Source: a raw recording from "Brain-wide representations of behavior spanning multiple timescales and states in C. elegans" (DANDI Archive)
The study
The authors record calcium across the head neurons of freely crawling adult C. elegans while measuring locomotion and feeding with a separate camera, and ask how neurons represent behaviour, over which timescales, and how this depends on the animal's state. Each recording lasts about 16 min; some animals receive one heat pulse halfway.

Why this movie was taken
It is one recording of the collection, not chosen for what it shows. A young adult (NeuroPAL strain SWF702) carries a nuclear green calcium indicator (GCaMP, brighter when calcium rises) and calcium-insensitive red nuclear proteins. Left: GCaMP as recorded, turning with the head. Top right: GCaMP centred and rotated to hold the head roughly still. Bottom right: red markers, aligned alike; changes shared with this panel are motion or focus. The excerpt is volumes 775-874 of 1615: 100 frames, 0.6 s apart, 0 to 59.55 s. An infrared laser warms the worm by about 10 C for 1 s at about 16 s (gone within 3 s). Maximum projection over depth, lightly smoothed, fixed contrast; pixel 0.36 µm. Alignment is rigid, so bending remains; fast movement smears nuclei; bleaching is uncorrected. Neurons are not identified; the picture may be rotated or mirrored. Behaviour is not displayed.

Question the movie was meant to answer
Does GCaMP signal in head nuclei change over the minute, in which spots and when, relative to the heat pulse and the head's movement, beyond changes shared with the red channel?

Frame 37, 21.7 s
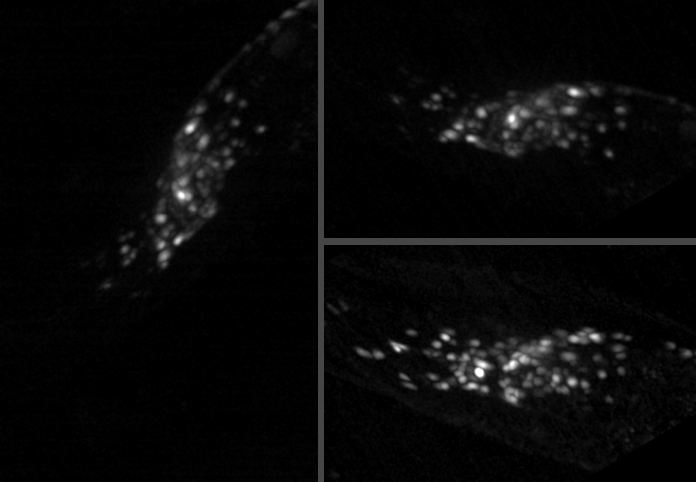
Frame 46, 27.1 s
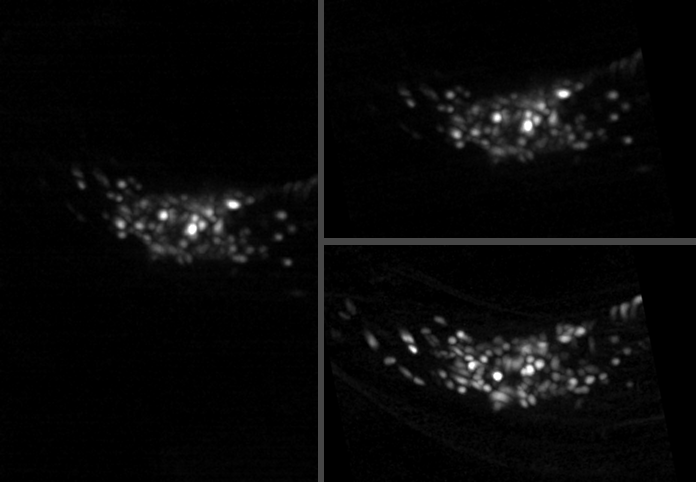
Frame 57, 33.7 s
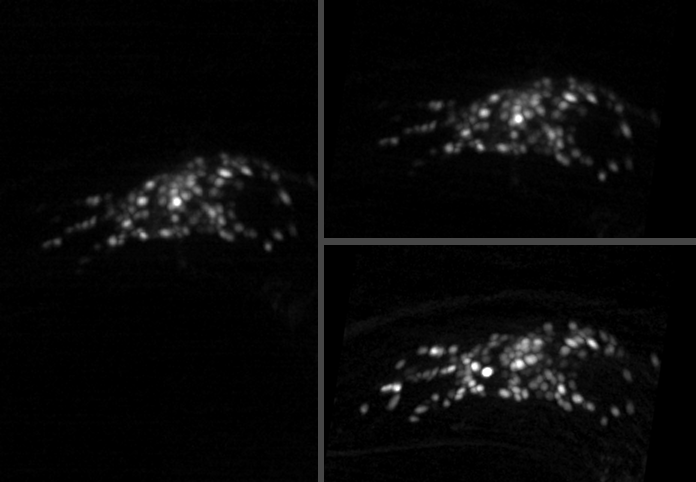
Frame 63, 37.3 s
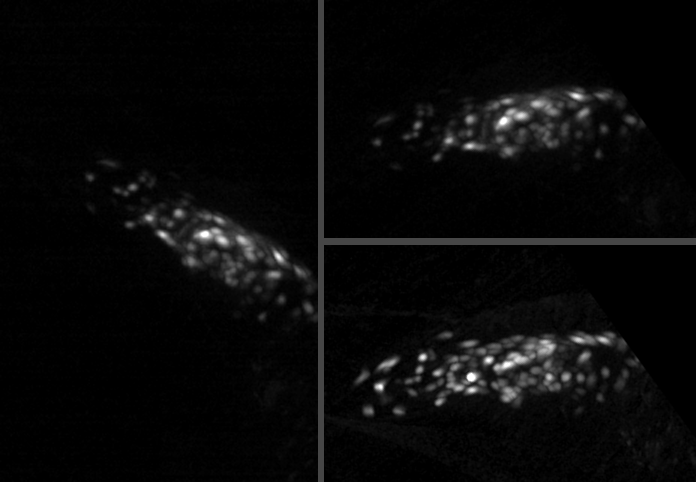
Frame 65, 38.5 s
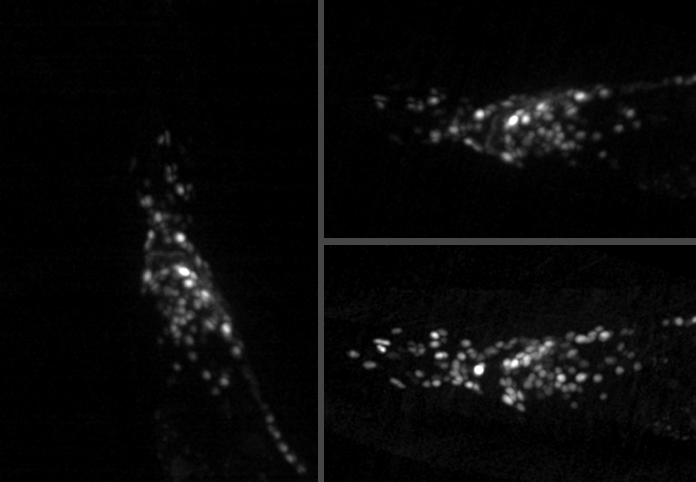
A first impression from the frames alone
Posterior neuron rises about 2 s after each post-heat reversal begins and peaks near or after its end: it may track reversal duration rather than heat or the reversal command. Frames: without a matching red rise, this GCaMP nucleus begins rising at about 18.6 s, stands out again from about 38.5 s and again from about 54.7 s. The behaviour record starts backing at 16.8, 36.1 and 52.3 s, so the lags are about 1.8, 2.4 and 2.4 s. In the second episode it is brightest at about 40.9 s, just after backing ends at 40.3 s, and in the first it declines slowly after backing ends. Inference: the cell is recruited or integrates during backing and is unlikely to start it. The pre-heat reversal lasted only about 3 s (12.0-15.1 s), so a cell with a 2 s lag might hardly show there. Its absence then need not mean heat gating, which weakens the earlier reading. Slow nuclear GCaMP could cause part of the lag.

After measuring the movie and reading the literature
A worm neuron that brightens throughout backing
In one worm, a nerve cell at the rear of the head began to brighten within about half a second each of the four times the worm crawled backward, once before and three times after a heat pulse, and faded slowly afterwards; whether it measures how long the worm backs up is not established.

Untested here: the cell's identity, indicator kinetics, velocity or posture as the driver, and amplitude against duration over the full recording. The claim therefore covers one cell in one worm.

Many head neurons are active while C. elegans crawls backward. The first reader saw one nucleus near the start of the ventral cord brighten in each reversal after heat, and proposed that it is recruited 2 s late and tracks reversal duration.

The cell is real. Hand-tracked in red through frames 2-100, its green/red ratio rises in 4 of 4 reversals, from about 0.4 at rest to as much as 1.58, with steady red and no matching change in its neighbour.

The lag is not supported. All four rises begin within about one 0.6 s frame of the recorded onset, and an integrator delayed by 2.4 s fits poorly (R2 0.79 against 0.97 at zero). The reported lag is when the spot becomes conspicuous. The claimed pre-heat silence fails too: the ratio goes from 0.39 to 0.53 at 12.0-15.1 s.

Duration coding stays open. Rises order with duration (about 0.14, 0.55, 0.71 and 1.13 for 3.1, 4.2, 7.3 and 10.3 s), but absolute peaks do not, the 7.3 s reversal is cut off, and the signal levels off before backing ends in two of them. The shortest reversal is also the only pre-heat one. A heat-raised gain is a serious rival: the initial slope is about three times lower before heat, and the model without heat reaches R2 0.95 only with a baseline far below the observed one.

In rec_16049387, 1 of 5 other movies, a similar cell of unproven homology rises fully in a long pre-heat reversal (0.46 to 1.16), which speaks against a need for heat. Its first rise comes about 3 s late, against my timing, and its response to a 3 s reversal is within scatter. The other four movies were not quantified.

Could the processing make it? Gamma was inverted, red is steady, and rigid alignment cannot produce a green-only rise. Maximum projection could mix in a nucleus at another depth. The 0.6 s sampling limits onset precision. The excerpt contains four reversals and cuts off the last.

The nearest paper opened reports ramps during reversals in SAAV and RMDV. The source, whose general subject is behaviour encoding over several timescales, could not be opened. At most, this adds one location to a known kind of signal.

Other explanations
1) Recruitment 2 s late: about 5% for A (0 of 4 reversals show it); 1 of 2 long reversals of the similar cell in rec_16049387 does show a late rise of about 3 s.
2) Heat raises the gain without strict gating: about 40%. For: first-3 s slope 0.043/s before against 0.163, 0.120, 0.148/s after; R2 0.969 with a separate pre-heat gain against 0.950 without; and the no-heat fit needs a baseline of 0.068 and a start of 0.534, against an observed rest of 0.38-0.45, so it describes the pre-heat period badly. Against: one pre-heat reversal only, with heat and short duration confounded; the similar cell in rec_16049387 ramps fully before heat.
3) Plain on/off reversal cell smoothed by slow nuclear indicator: about 50%, overlapping with the best explanation. Plateaus in reversals 2 and 4 fit it as well as a leaky integrator.
4) Focus, motion or overlap: under 5%; red steady. A nucleus overlapping in depth cannot be excluded.
5) Direct thermal response: under 5%; A rises again at 36 and 52 s. Whole-head ratio dips 0.50 to 0.35 at about 16-17 s, the opposite sign, and this may distort A's baseline at the 16.8 s onset.

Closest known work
Nearest opened: PMC11326294 (passages read). Same: NLS-GCaMP7f in moving worms; activity ramps during reversals (SAAV, RMDV), SAA and SMD peak near reversal ends, and ramping SAA may influence reversal duration. Differs: identified head-steering cells, oscillating with head bends; here an unidentified cord-side cell. Left as new: at most one more location for a reversal-related ramp.
PMC7014571 (passages read): SMD reversal activity promotes reversal termination; different cells.
PMC9882198 (passages read): the group's multi-timescale encoding model; not this cell.
PMC13277833 (passages read): neurons integrating repeated aversive stimuli; mentions an earlier stable response to one noxious thermal stimulus; not reversal duration.
PMC8439659 (not opened, abstract only): AVA transients during backward locomotion.

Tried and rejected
Automated tracking of all nuclei to obtain fast comparison cells failed validation (within 6 px of hand positions in 39% of frames for A and 30% for B) and is not used. The first trace script crashed at the whole-head step and was rerun. B as the driver of A's slope: correlation -0.02, rejected. A firm homologue was sought by eye in four further movies without success. My first report's statement that peaks order with duration was wrong for absolute peaks and has been replaced; its weight on the no-heat fit was too high, because that fit's baseline does not match the data.

